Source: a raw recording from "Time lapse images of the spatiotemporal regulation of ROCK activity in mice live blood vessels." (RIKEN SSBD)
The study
Subcutaneous arterioles of living mice were imaged by two-photon microscopy before and after focal laser ablation, a model of vasospasm. Mice expressed FRET biosensors for ROCK, ERK or PKA, or a calcium sensor in smooth muscle; some received fasudil, hexamethonium, atropine or PBS.

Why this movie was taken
It is one of several ROCK-sensor recordings with the ROCK inhibitor fasudil (presumably given beforehand, dose unknown), alongside control, PBS and other drug groups. Top: grey, total sensor fluorescence (structure). Bottom: FRET/CFP ratio relative to baseline, blue 0.8, green 1.05, red 1.3 (higher = more ROCK activity), dim where signal is weak, grey where saturated. One optical plane, 145 x 36 µm, 0.284 µm/pixel; 49 frames, 5.01 s apart, 0-240 s. Frames 1-10 are baseline; 11-24 are black (no images). Ablation fell in this gap, perhaps with more than one shot; imaging resumes at frame 25 (119 s). Saved target: 51% across, 72% down. The sensor is not specific to smooth muscle. The ratio is uncalibrated, can drift or shift with focus, and is unreliable in burned tissue and flowing blood. Oblique lumen streaks are probably blood cells. No motion correction.

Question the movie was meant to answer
With fasudil given, do vessel shape and the ROCK sensor ratio differ before and after focal laser ablation, and if so where and when?

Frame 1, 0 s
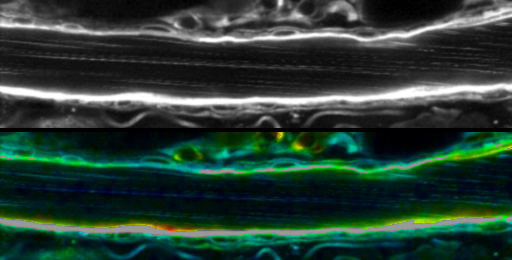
This is a living subcutaneous arteriole cut lengthwise: an endothelium-lined lumen, a thin coat of circumferential smooth muscle, and surrounding connective tissue. In arterioles generally, muscle contracts when calcium-calmodulin activates myosin light-chain kinase. ROCK sustains that contraction by inhibiting myosin phosphatase, so myosin stays phosphorylated even as calcium falls. Focal laser injury can provoke spasm, and fasudil, presumably already given, should blunt the ROCK-dependent part. The test is whether the vessel still narrows, and whether sensor ratio still rises, after ablation near the wall roughly midway along this segment.

For now the arteriole is open and perfused. Its lumen is about 15-17 µm wide between the inner edges of its walls, with no focal constriction, and fine oblique streaks, probably moving blood cells smeared by the scan, run throughout it. Low, elongated profiles along the outer wall are probably muscle cells cut across, while wavy strands and small rings outside suggest matrix fibres and neighbouring cells or small vessels. The readable wall is mostly near the middle of the ratio scale, with a few higher patches, but this does not measure how completely fasudil blocks ROCK. Much of the wall to be targeted is saturated, so ROCK activity cannot be read there; its bright lining may include endothelium as well as muscle.

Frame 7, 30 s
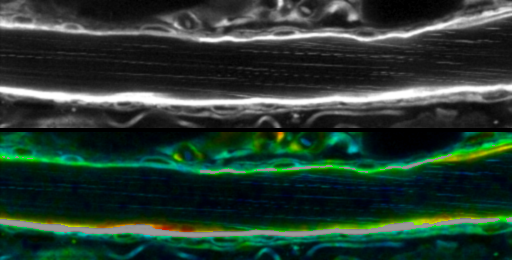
The arteriole holds a steady calibre through these 30 s of baseline: the lumen stays about 15-17 µm wide, the outer wall cells keep their places, and blood-cell streaks cross it in every frame. The circumferential muscle is therefore neither shortening nor relaxing appreciably, with no visible slow rhythmic vasomotion. Whether fasudil has lowered resting tone cannot be judged without a pre-drug diameter.

ROCK-sensor ratio shows no sustained trend. The outer muscle coat and the opposite lining, which is mostly unsaturated, hold to within about 0.01. The higher patches along the luminal edge of the wall to be targeted grow, shrink and slide between frames, as does the contour of the lining there. This is faster and less consistent than a progressive activation; pulse-driven wall motion during scanning, beside saturated signal, is a likely cause. Those are the backgrounds that any post-ablation rise must exceed.

Outside the arteriole, oval bodies appear inside some small rings, probably blood cells, which supports reading those rings as small vessels.

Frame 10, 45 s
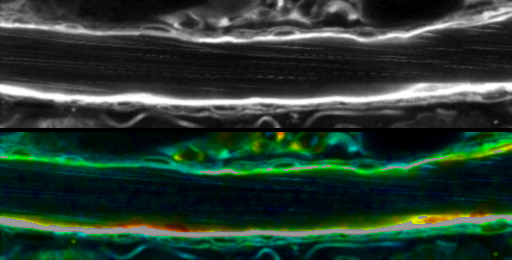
The arteriole ends its baseline open and perfused, with a nearly unchanged lumen and blood-cell streaks still crossing it. Over these 45 s the muscle coat shows no contraction or slow vasomotion, so a sustained narrowing after ablation would stand out.

The one local change is in the wall to be targeted, well to one side of the aim point. There the lining thickens slightly into the lumen, by roughly a micrometre, over the last two frames, and a patch of higher ROCK-sensor ratio becomes readable along it. The outer wall cells beneath and the opposite wall stay put, which argues against muscle shortening. Probably the optical plane now grazes a different part of the lining: small vessels outside the arteriole also change in outline, consistent with a slight tissue or focus shift. Real local ROCK activation is not excluded, but two frames beside saturated signal cannot establish it. This patch predates injury, so persistence there after the gap should not be credited to ablation.

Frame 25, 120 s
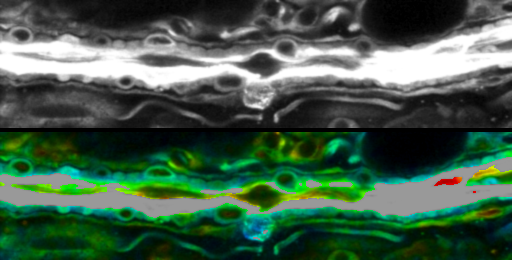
The arteriole has gone into spasm despite fasudil. Its 15-17 µm lumen is now a folded slit, closed in places, with one pocket about 6-7 µm high opposite the injury, a granular body just outside the targeted wall. Both outer walls have drawn inward along the whole field and have pulled their surroundings with them: the large dark round body, probably a fat cell, sits about 3-4 µm closer to the vessel axis. Recognisable landmarks remain, so a focus shift alone is unlikely, although tissue beyond the targeted wall also shows a changed plane. The flat outer profiles have become plump rings and beads, as expected of circumferential muscle cells thickening as they shorten; the dark ring centres are probably nuclei. Flow streaks are no longer evident, so perfusion has probably fallen sharply.

The readable outer muscle coat stays at or below mid-scale. Its ROCK-sensor ratio is only about 0.03 above baseline, no more than the tissue outside the arteriole, so this looks like a field-wide shift rather than muscle activation. Calcium-driven myosin phosphorylation could produce this contraction, but residual ROCK activity is not excluded: the thickened inner wall, probably compacted lining, is saturated. Higher ratios border that saturation, and the burn's low ratio is unreliable. Onset and speed are hidden in the gap.

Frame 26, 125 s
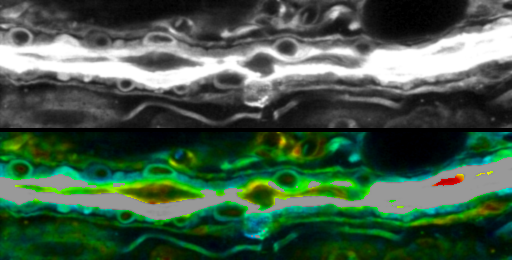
The arteriole remains in spasm, and its closure is being redistributed along the segment. Toward the end beside and beyond the large dark round body (probably a fat cell), the remaining lumen pocket has disappeared. The targeted-side lining has moved inward by about 3 µm and meets the opposite lining, while the muscle coat behind it looks thicker and nearby tissue specks hold position. This suggests that muscle there is still shortening.

On the other side of the injury, a slit has opened into a pocket about 4-5 µm high, and the lumen between it and the pocket opposite the injury has pinched shut. Residual blood was probably squeezed into less constricted stretches, rather than the muscle relaxing generally. Some muscle rings and outside fibres also change outline, so a slight plane shift contributes.

ROCK-sensor ratio still shows no clear rise in the readable outer coat. Warmer ratios line the pockets and saturated edges, where they cannot be assigned to muscle activation.

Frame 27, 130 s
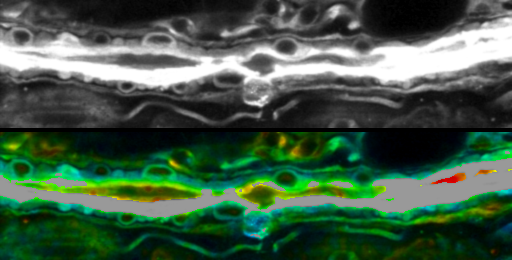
The arteriole stays in spasm, but the residual lumen on the side of the injury away from the fat cell is changing shape. The pocket that had just opened there flattens from about 5 to 3-4 µm and lengthens along the axis, away from the wound. The outer muscle rings beside it barely move, so this looks more like trapped fluid or blood spreading into a neighbouring slit than general relaxation. Slight shifts in focus also contribute, since some rings and the outside tissue change texture.

The neck between this pocket and the one opposite the injury remains nearly shut, the pocket opposite the injury keeps its size, and the lumen by the fat cell stays closed. Sustained muscle shortening is probably holding these closures.

The outer muscle coat again shows no ROCK-sensor rise. Less of the opposite lining is saturated, exposing mid-to-high ratios along the pocket, but newly readable pixels are not evidence of activation.

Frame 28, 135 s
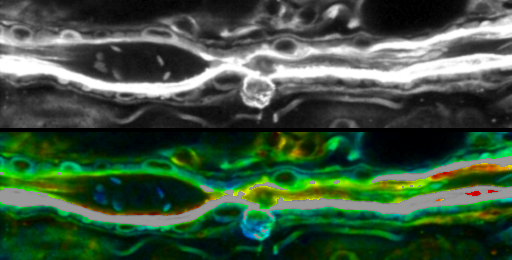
The arteriole is reopening abruptly on the side of the injury away from the fat cell, while the wound stays a block. Within 5 s the pocket there swells from about 3-4 to 11-12 µm high. Its folded lining stretches smooth and thin, and both muscle layers move outward as several plump rings flatten. Blood probably entered under pressure and distended the contracted wall; muscle relaxation, perhaps helped by fasudil, may have let it yield. The expansion is too large for the trapped fluid I invoked earlier to explain alone. Discrete bodies, probably blood cells, lie inside without the earlier streaks, consistent with slow or stalled flow behind the closed neck.

Opposite the injury the pocket shrinks and hazes over, whereas beyond the fat cell a thin slit reopens. Outside fibres blur, so some plane shift contributes.

The outer muscle's ROCK-sensor ratio stays at or below mid-scale, showing no fall that would explain reopening. Warm lining beside the wound partly reflects lost saturation.

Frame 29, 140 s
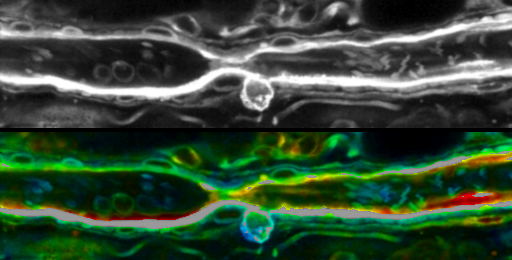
The arteriole is now reopening on both sides of the injury, which leaves the spasm as a short neck just beside the wound. On the fat-cell side, the slit widens within 5 s to roughly 7-10 µm and joins the pocket opposite the injury. Its folded linings separate and thin, and the muscle coat behind them flattens while outside fibres and specks on the targeted side hold position. On the other side, the lumen reaches about 13 µm and its far end opens too. Blood pressure is probably pushing apart muscle that is relaxing, or holding with less force; faster relaxation under fasudil is plausible but untested here.

Flow is not clearly restored. Blood cells on the fat-cell side trace zigzags, suggesting they rock back and forth during the scan, while ring-shaped cells beyond the neck look nearly still.

The outer muscle's ROCK-sensor ratio stays at or below mid-scale. The opposite lining, now mostly unsaturated again, reads above baseline: about 1.11 against 1.03 on the fat-cell side and 1.05 against 1.00 on the other. Small vessels outside have risen too, by about 0.05, so perhaps only the excess on the fat-cell side belongs to this wall. Higher ratios along the targeted-side lining adjoin saturation, so activation there is not established.

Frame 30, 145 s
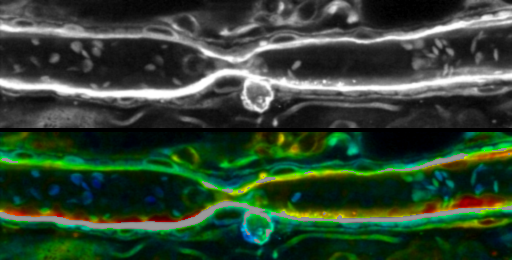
The arteriole keeps dilating on the fat-cell side of the injury, where the lumen widens from about 7-10 to 10-12 µm. The targeted-side wall moves outward and thins as the muscle coat flattens toward a nearly fixed outside fibre, so its circumference is still growing, probably through pressure acting on relaxing muscle. On the other side the far end still opens, from about 10 to 14 µm, while the stretch nearer the wound gains only about 1 µm and reaches 14-15 µm, a little short of its 16-17 µm baseline. The neck stays only about 2 µm wide and hazy, perhaps still plugged.

Blood cells now appear as separate ovals rather than streaks or zigzags, so flow has nearly stalled. On the fat-cell side they cluster toward the far end, leaving mostly plasma near the wound.

Bright granules now stand out on the targeted-side lining beside the wound. They could be adhering platelets or fragments of damaged endothelium.

The outer muscle's ROCK-sensor ratio still shows no clear change during this dilation, and the opposite lining holds its raised value. The warm band along the granular lining appears as saturation recedes.

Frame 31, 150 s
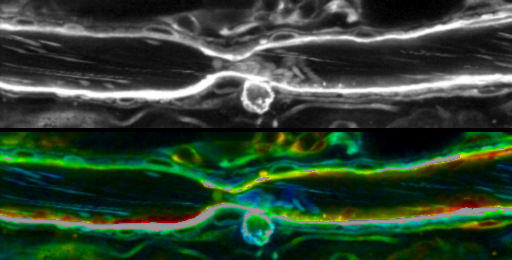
Blood is moving through the arteriole again on both sides of the injury, and its muscle is still lengthening. The nearly still ovals have given way to oblique streaks, steeper than at baseline and so probably from slower cells, while the lumen gains up to about 1.5 µm, reaching about 14-15 µm on one side and 12-13 µm on the fat-cell side. The simultaneous return suggests that blood is passing the neck, perhaps because a plug loosened or pressure built up. The neck itself opens from about 2 to 3 µm here, and it may be wider outside this plane.

Just beyond the neck on the fat-cell side, hazy, curved bodies crowd the lumen. They are probably blood cells, possibly with platelets, circling slowly in the shelter of the constriction or beginning to aggregate. A round body about 3 µm across sits at the neck's other mouth. The ring-shaped cells there have gone, and fewer granules stand out on the lining, so some may have been only loosely attached.

The outer muscle's ROCK-sensor ratio remains unchanged; the crowded bodies' low ratio is unreliable and says nothing about muscle.

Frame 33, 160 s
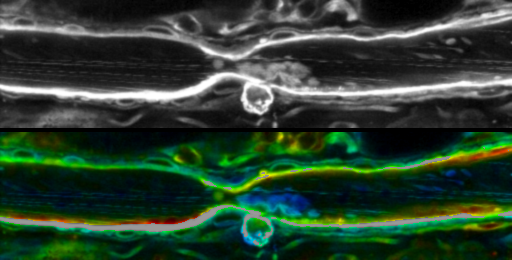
A clot is probably forming in the arteriole just past the neck on the fat-cell side, while blood keeps flowing. The loosely crowded bodies first smear into a fan, then gather into a lobed mass about 20 µm long and 6-8 µm high against the injured side. Its persistence beside moving blood favours aggregation, probably platelets with trapped blood cells on damaged lining, over circling alone. The smearing suggests it is still loose and pushed about by flow.

Blood streaks on the side away from the fat cell have flattened into near-axial dashes, suggesting faster flow, since the scan catches a faster cell on fewer lines. On the fat-cell side they remain steeper than at baseline, and slow ovals drift near the opposite wall, so flow past the mass is still slow and uneven. The neck is about 3.5 µm wide.

The muscle coat is now dilating slowly, to about 15 µm on one side and 13-14 µm on the fat-cell side, where most of the gain occurs. Its readable ROCK-sensor ratio shows no sustained change, and the clump's low ratio is unreliable.

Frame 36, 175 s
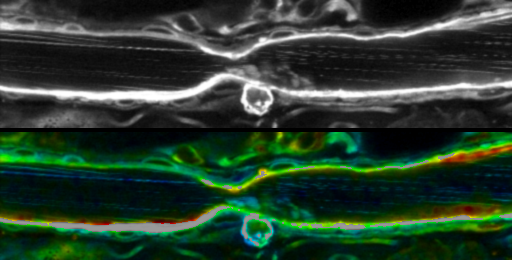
The loose clot just past the neck is breaking up as blood flow strengthens. At 165 s its mass smears into comb-like bands, probably shaken back and forth by the pulse during the scan. By 170 s it has separated into a small remnant at the neck and a lobed clump farther along, and by 175 s only the remnant and a few faint lobes remain in this plane. So the aggregation I inferred at 160 s was weakly held, and shear probably tore pieces away; some may simply have moved out of plane.

A round body about 3 µm across lodged in the neck also leaves, and a similar one appears just past it at 170 s. Together with the trailing clump, this suggests flow toward the fat-cell side. Long, near-axial streaks now cross both sides.

The neck remains about 4-5 µm wide, so clearance rather than muscle relaxation probably improved flow. Elsewhere the lumen gains little, at about 15 µm. The outer muscle's ROCK-sensor ratio shows no sustained change.

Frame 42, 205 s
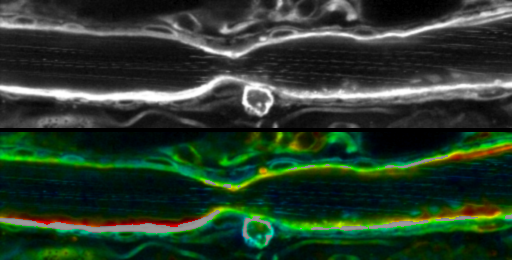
The arteriole clears the loose clot completely from the neck in this plane, and its last narrowed ring begins to give. The remnant breaks into small lobes at 180 s. At 185 s a rounded piece sits just past the neck, and by 190 s a similar clump lies about 30 µm farther along the injured side, which again suggests flow toward the fat-cell side. After 195 s, streaks cross the neck unobstructed.

The neck widens slowly, from about 4 to 5 µm, while the lumen elsewhere is nearly back to baseline, at about 15-16 µm. Both walls still bulge inward at the neck, so residual muscle contraction is likelier than one-sided wound swelling, though burned wall may also be stiff.

Small ovals near the far targeted-side lining at 205 s are probably slow clot fragments or leukocytes. The granules beside the wound persist, as adherent platelets would.

The outer muscle's ROCK-sensor ratio stays at or below mid-scale. The lining is different: opposite the wound and toward the fat cell it still reads about 1.09, steadily above its baseline of 1.03, although full calibre has nearly returned. Endothelium may be reporting injury or restored flow, but tissue outside is also slightly raised. The high band beside saturated lining fluctuates and cannot be assigned.

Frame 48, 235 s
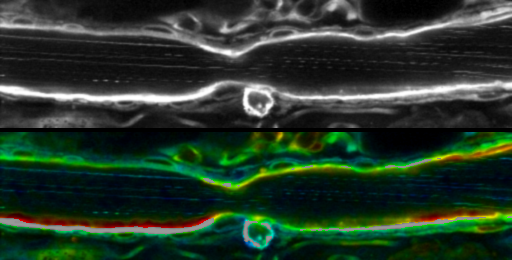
The arteriole's last contracted ring keeps yielding slowly, while the injured lining beside it still sheds small clots. The neck widens from about 5 to 6-7 µm over 30 s, mostly because the targeted-side bulge settles outward; the opposite bulge hardly moves. Elsewhere the lumen is back at its baseline 15-17 µm, so the residual spasm is confined to the wound. Muscle there probably still holds force, though stiff burned wall could also contribute.

Haze over the lining beside the burn gathers by 220 s into a lobed clump about 4-5 µm across, which is gone from this plane by 225 s. This is probably a small platelet aggregate that blood flow quickly carried away. The far fragments are gone by 215 s. Most granules on the injured lining fade by 235 s, leaving one small nub, so most were detached or moved out of plane. Long near-axial streaks show sustained flow.

The outer muscle's ROCK-sensor ratio stays at or below mid-scale as the neck widens, and the lining's raised ratio does not fall with it, so the movie ties neither this relaxation nor the residual contraction to a measurable ROCK change.

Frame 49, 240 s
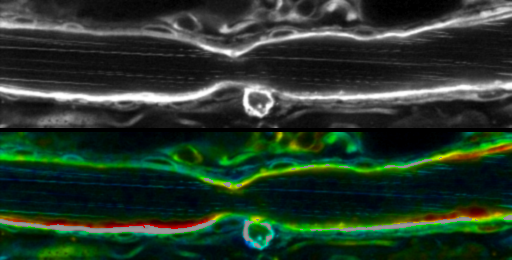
The arteriole ends the movie open and flowing, with a persistent contracted ring beside the burn. Over these last 5 s its walls barely move: the neck stays about 6-7 µm wide and the lumen elsewhere is at its baseline 15-17 µm. Long, near-axial blood-cell streaks pass through the neck, and no new clump appears on the injured lining.

The higher-ratio patch on the far targeted-side lining, past the fat cell, regroups along the saturated edge, while the readable outer muscle coat still sits at or below mid-scale. The opposite lining toward the fat cell remains raised, near 1.09 against a baseline of 1.03.

So with fasudil presumably given, ablation still caused near-closure, which largely reversed between about 135 and 175 s everywhere except at the wound. Saturation hides much of the targeted-side lining, and the gap hides any brief early ROCK rise. One control and one PBS recording also narrowed sharply but stayed constricted for about two minutes of imaging, so faster recovery under fasudil is plausible. Single recordings with gaps of different length cannot establish it; residual muscle force and stiff burned wall remain possible causes of the neck.

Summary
An arteriole's calibre reflects circumferential muscle force opposing blood pressure. Calcium-driven myosin phosphorylation generally starts contraction, and ROCK sustains it by inhibiting myosin phosphatase; in an isolated artery, fasudil reversed endothelin constriction without significantly altering calcium (PMC1315339). During baseline (0-45 s) the lumen stayed at 15-17 µm and blood flowed. By 120 s, after the unseen ablation, the arteriole had nearly closed across the field and pulled its surroundings inward; its flat outer-wall profiles had become plump rings, as expected of shortened muscle cells. Closure was redistributed at 125-130 s. The side away from the fat cell reopened abruptly at 135 s and the fat-cell side at 140 s, probably because blood pressure distended muscle that was yielding. Flow stalled at 145 s, resumed slowly at 150 s and looked as fast as baseline from about 170 s. A loose mass, probably platelets with trapped blood cells, gathered past the neck by 160 s, broke up from 165 s and cleared this plane after 195 s. By 235-240 s calibre matched baseline except for a 6-7 µm neck beside the burn.

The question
Partly. Vessel shape clearly differed before and after ablation: open at 0-45 s, nearly closed along the segment at 120-130 s, recovering from 135 s, near baseline by about 175 s, and still narrowed beside the burn at 240 s. The readable outer muscle coat stayed at or below mid-scale, rising about 0.03, no more than tissue outside the vessel. The inner lining rose more. Opposite the wound toward the fat cell, where much of it is unsaturated, it went from 1.03 to 1.11 by 140 s and stayed near 1.09; the opposite lining on the other side rose from 1.00 to 1.05. Small vessels outside also rose by 0.03-0.06, so only part of this may be local. Still higher bands on the targeted side, on both sides of the neck, adjoin saturation and cannot be assigned to ROCK. The gap hides onset. One control and one PBS recording stayed constricted for about two minutes of imaging, whereas another fasudil recording regained most of its calibre in about a minute. This favours faster recovery with fasudil, but so few recordings, with unequal gaps, do not prove it.

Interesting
1. The lasting neck is centred roughly 8 µm from the burn, away from the fat cell, over a plump oval profile that is probably a muscle cell and shows no ratio rise. Surviving neighbours may hold the contraction while the burned site cannot. The offset is clear, the cause moderately likely. Test with muscle-specific calcium imaging, volume stacks and a late dilator: a neck that dilates would argue against stiff scar.

2. The probable clot formed past the neck once flow returned, then fragmented as flow strengthened. Weak platelet adhesion and shear could explain this. Another fasudil recording grew a mass from the injured wall that filled the lumen and stopped flow, so fasudil does not simply prevent clots. Aggregation is fairly likely, its composition unproven. Label platelets and fibrin, and compare fasudil with PBS at measured flow.

3. The inner lining's raised ratio persists after reopening while outer muscle stays at or below mid-scale. Endothelium might respond to injury or restored shear; confidence is low to moderate, because the field as a whole also shifts. In the control recording, strong high-ratio lining bands develop beside the closed segment, so such rises are not peculiar to fasudil. Test endothelial-specific and ROCK-insensitive sensors at lower gain, with a vehicle group.

